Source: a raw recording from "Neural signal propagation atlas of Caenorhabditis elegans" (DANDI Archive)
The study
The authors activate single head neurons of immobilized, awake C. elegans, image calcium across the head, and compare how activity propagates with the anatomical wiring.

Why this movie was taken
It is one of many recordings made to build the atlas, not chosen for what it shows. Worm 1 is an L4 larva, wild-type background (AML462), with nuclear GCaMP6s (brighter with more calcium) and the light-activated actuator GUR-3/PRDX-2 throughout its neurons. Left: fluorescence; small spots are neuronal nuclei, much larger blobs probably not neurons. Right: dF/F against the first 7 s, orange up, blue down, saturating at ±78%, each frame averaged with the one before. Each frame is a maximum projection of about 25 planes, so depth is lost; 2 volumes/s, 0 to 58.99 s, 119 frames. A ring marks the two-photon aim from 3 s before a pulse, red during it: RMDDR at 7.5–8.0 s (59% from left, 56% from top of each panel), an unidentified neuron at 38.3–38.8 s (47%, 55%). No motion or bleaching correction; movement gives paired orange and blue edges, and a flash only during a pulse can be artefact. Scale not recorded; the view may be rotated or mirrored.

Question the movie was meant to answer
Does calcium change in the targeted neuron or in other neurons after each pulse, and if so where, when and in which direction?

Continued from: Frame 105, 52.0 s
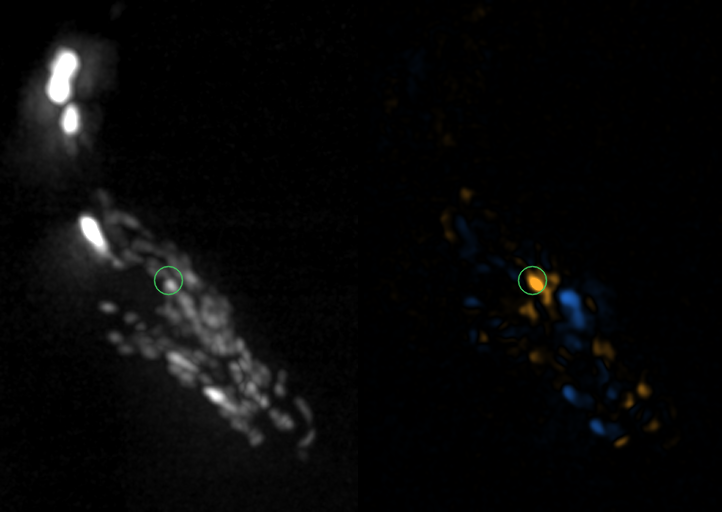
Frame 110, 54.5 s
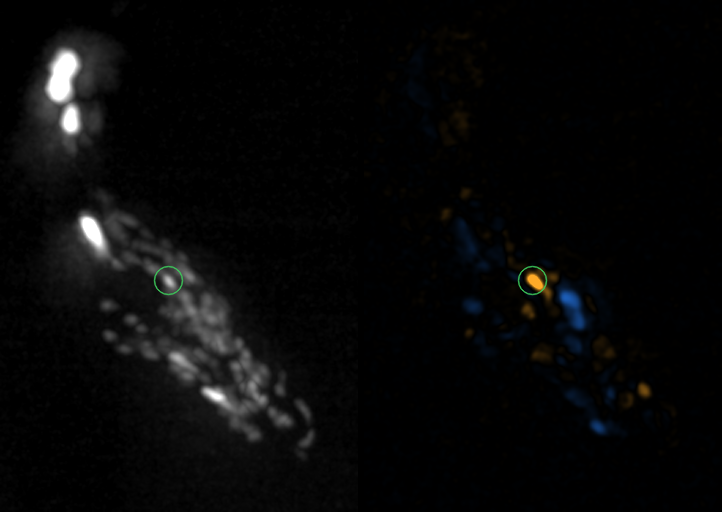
The second target neuron holds its high calcium state to 54.5 s, almost 16 s after its pulse, while the neighbour touching its inner edge does not recover. The target's nucleus settles back toward the middle of the aimed spot by 53.0 s and stays strong, so the inward shift at 52.0 s was not what kept it bright. The neighbour remains a weak, narrowing streak even after that return, which makes its decline more secure. The target therefore probably sustains itself through lingering GUR-3/PRDX-2 drive or its own membrane currents.

Most paired edges at the far end fade, as expected when movement subsides, but one compact nucleus there stays raised. It has climbed gradually since about 46 s, so it is probably gaining calcium, as a late follower or spontaneously. The patch by the gap varies from volume to volume but keeps well above its earlier level after the jolt, so a slow calcium rise is plausible there too.

The end of the brightest far-end spot, dim since just after the first pulse, recovers most of its loss between about 52 and 54.5 s. A reversible change like this argues against bleaching and fits a neuron regaining activity, although a return of position is possible. The two inward nuclei do not recover.

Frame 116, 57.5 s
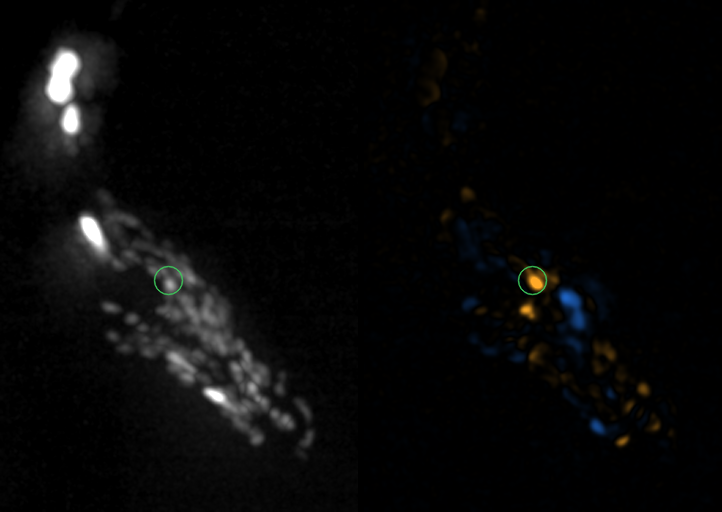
The second target neuron stays in its high calcium state almost 19 s after its pulse, though it may be starting to ease. Its fluorescence drops by about a sixth at 56.5 s and stays there to 57.5 s. The nucleus shifts inward only at 57.5 s, after the drop began, so sideways movement does not account for all of it, though a change of focus could. The neighbour touching its inner edge is almost back to baseline, its streak returning faintly at 55.5–56.0 s and then vanishing, so the target outlasts it, as lingering GUR-3/PRDX-2 drive or its own currents would allow.

The head twitches twice, with paired edges spreading through the far end at 55.5–56.0 s, subsiding, then returning at 57.5 s. The patch by the gap strengthens both times, so its peak at 57.5 s is partly movement. In the quieter volumes between, however, it still sits well above its early level, which favours a real calcium rise underneath. The compact far-end nucleus also stays raised through the quiet interval, but its slow climb does not tie it closely to the pulse. The two inward nuclei remain low.

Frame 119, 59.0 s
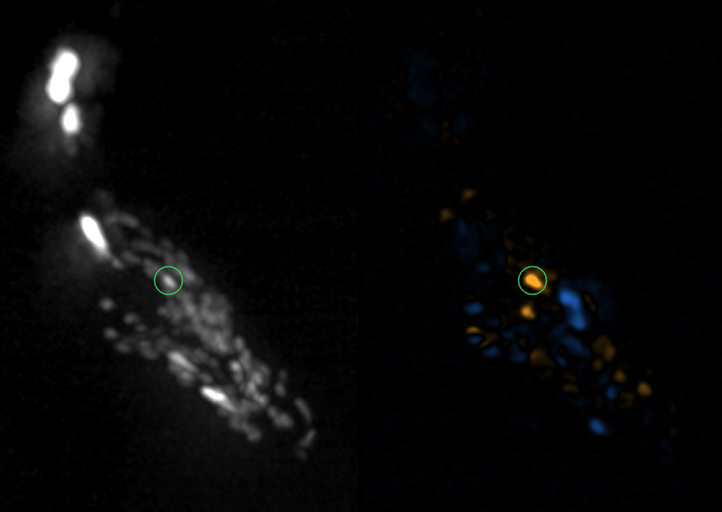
The second target neuron is still in its high calcium state as the recording ends, about 20 s after its pulse. Its increase returns toward the middle of the aimed spot by 58.5 s, so the inward shift at 57.5 s was displacement. Its fluorescence is still a little below the level held to 56.0 s, so slight easing remains possible, but it is more than twice its pre-pulse level. Recovery is never seen, so how long lingering GUR-3/PRDX-2 drive or the cell's own currents could hold it remains unknown.

The head is settling again: far-end edges fade by 58.5 s, while new paired edges appear among nuclei across the gap. The patch by the gap remains as a compact nucleus nearly twice as bright as at the start, after a gradual climb, so movement alone is an unlikely explanation. The compact far-end nucleus also stays raised. Neither has a sharp pulse-linked onset.

The two nuclei inward of RMDDR end at about a third and a half of their starting brightness, and one dim far-end nucleus persists. The movie therefore supports late, sustained increases at or beside both targets, but proves neither propagation nor inhibition.

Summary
Head neurons convert depolarization into calcium entry, read here by nuclear GCaMP6s, and pass activity on by synapses, gap junctions and neuropeptides. Before the RMDDR pulse (7.5–8.0 s) most neurons flickered around rest, but two bright nuclei just inward of RMDDR were already dimming and continued to the end. RMDDR, or an adjacent nucleus, showed no immediate rise. A signal appeared at about 12 s, reached roughly three times baseline by 18 s, stepped down at 24–25 s and was nearly gone by 37.0 s. Lingering GUR-3/PRDX-2 drive or a persistent membrane state could sustain it.

A nucleus between the two targets rose from 31–34 s, before the second pulse (38.3–38.8 s), and stayed up. That pulse gave a brief target flash, probably an artefact. A touching neighbour then rose by 40.5 s, stayed high to about 50 s and declined. The target rose from about 42.5 s, was strong from 46.5 s and was still high at 59.0 s. Head jolts, at 33.5, 37.0, 52.0, 55.5 and 57.5 s among others, made many brief paired edges that are weak evidence of neural activity.

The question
Partly answered. Calcium probably increased at or beside both targets, about 4 s after each pulse ended: RMDDR's candidate is strong at 23.5 s, and the second target's signal is strong at 49.0 and 59.0 s. The target's neighbour increased about 1.7 s after the second pulse and is still strong at 49.0 s. It could be a follower, but direct excitation is possible. A patch by the gap and a compact far-end nucleus climbed slowly from about 46–50 s, without a sharp link to the pulse.

The decrease inward of RMDDR began before the first pulse, so neither pulse started it. One end of the brightest far-end spot was level until the first pulse, dimmed from 8–9 s to about a third below baseline and recovered from about 52 s; it is the best candidate for an evoked decrease, on one trial. Single pulses cannot exclude spontaneous activity. In another worm of this dataset, sustained rises also appeared in nuclei that were not the target. Neither propagation nor inhibition is established.

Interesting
1. The two nuclei inward of RMDDR lose calcium through the whole minute, ending at about a third and a half of their starting brightness while the typical nucleus holds steady. The nearer falls along a roughly exponential course. They may be relaxing from activity, spontaneous or evoked, that preceded the clip, so a slow fall can pass for inhibition when the baseline is short. Fairly confident in the decline, low confidence in its cause. Test: examine the recording before this clip, track both nuclei against a calcium-insensitive marker, and include sham pulses.

2. The second target outlasts its neighbour: both are high at 49.0 s, but only the target remains at 59.0 s. It may sustain its own activity. Fairly confident in the separation, not the mechanism. Test: silence the neighbour, and repeat in *unc-31* and *unc-13* mutants.

3. Both target-site signals start seconds after their pulses and last. Slow actuator chemistry could explain this better than cell-specific bistability, although RMD neurons do have two stable resting potentials in other work [PMC6602206]. Low to moderate confidence. Test: vary pulse length, compare a fast channelrhodopsin and use actuator-free controls.

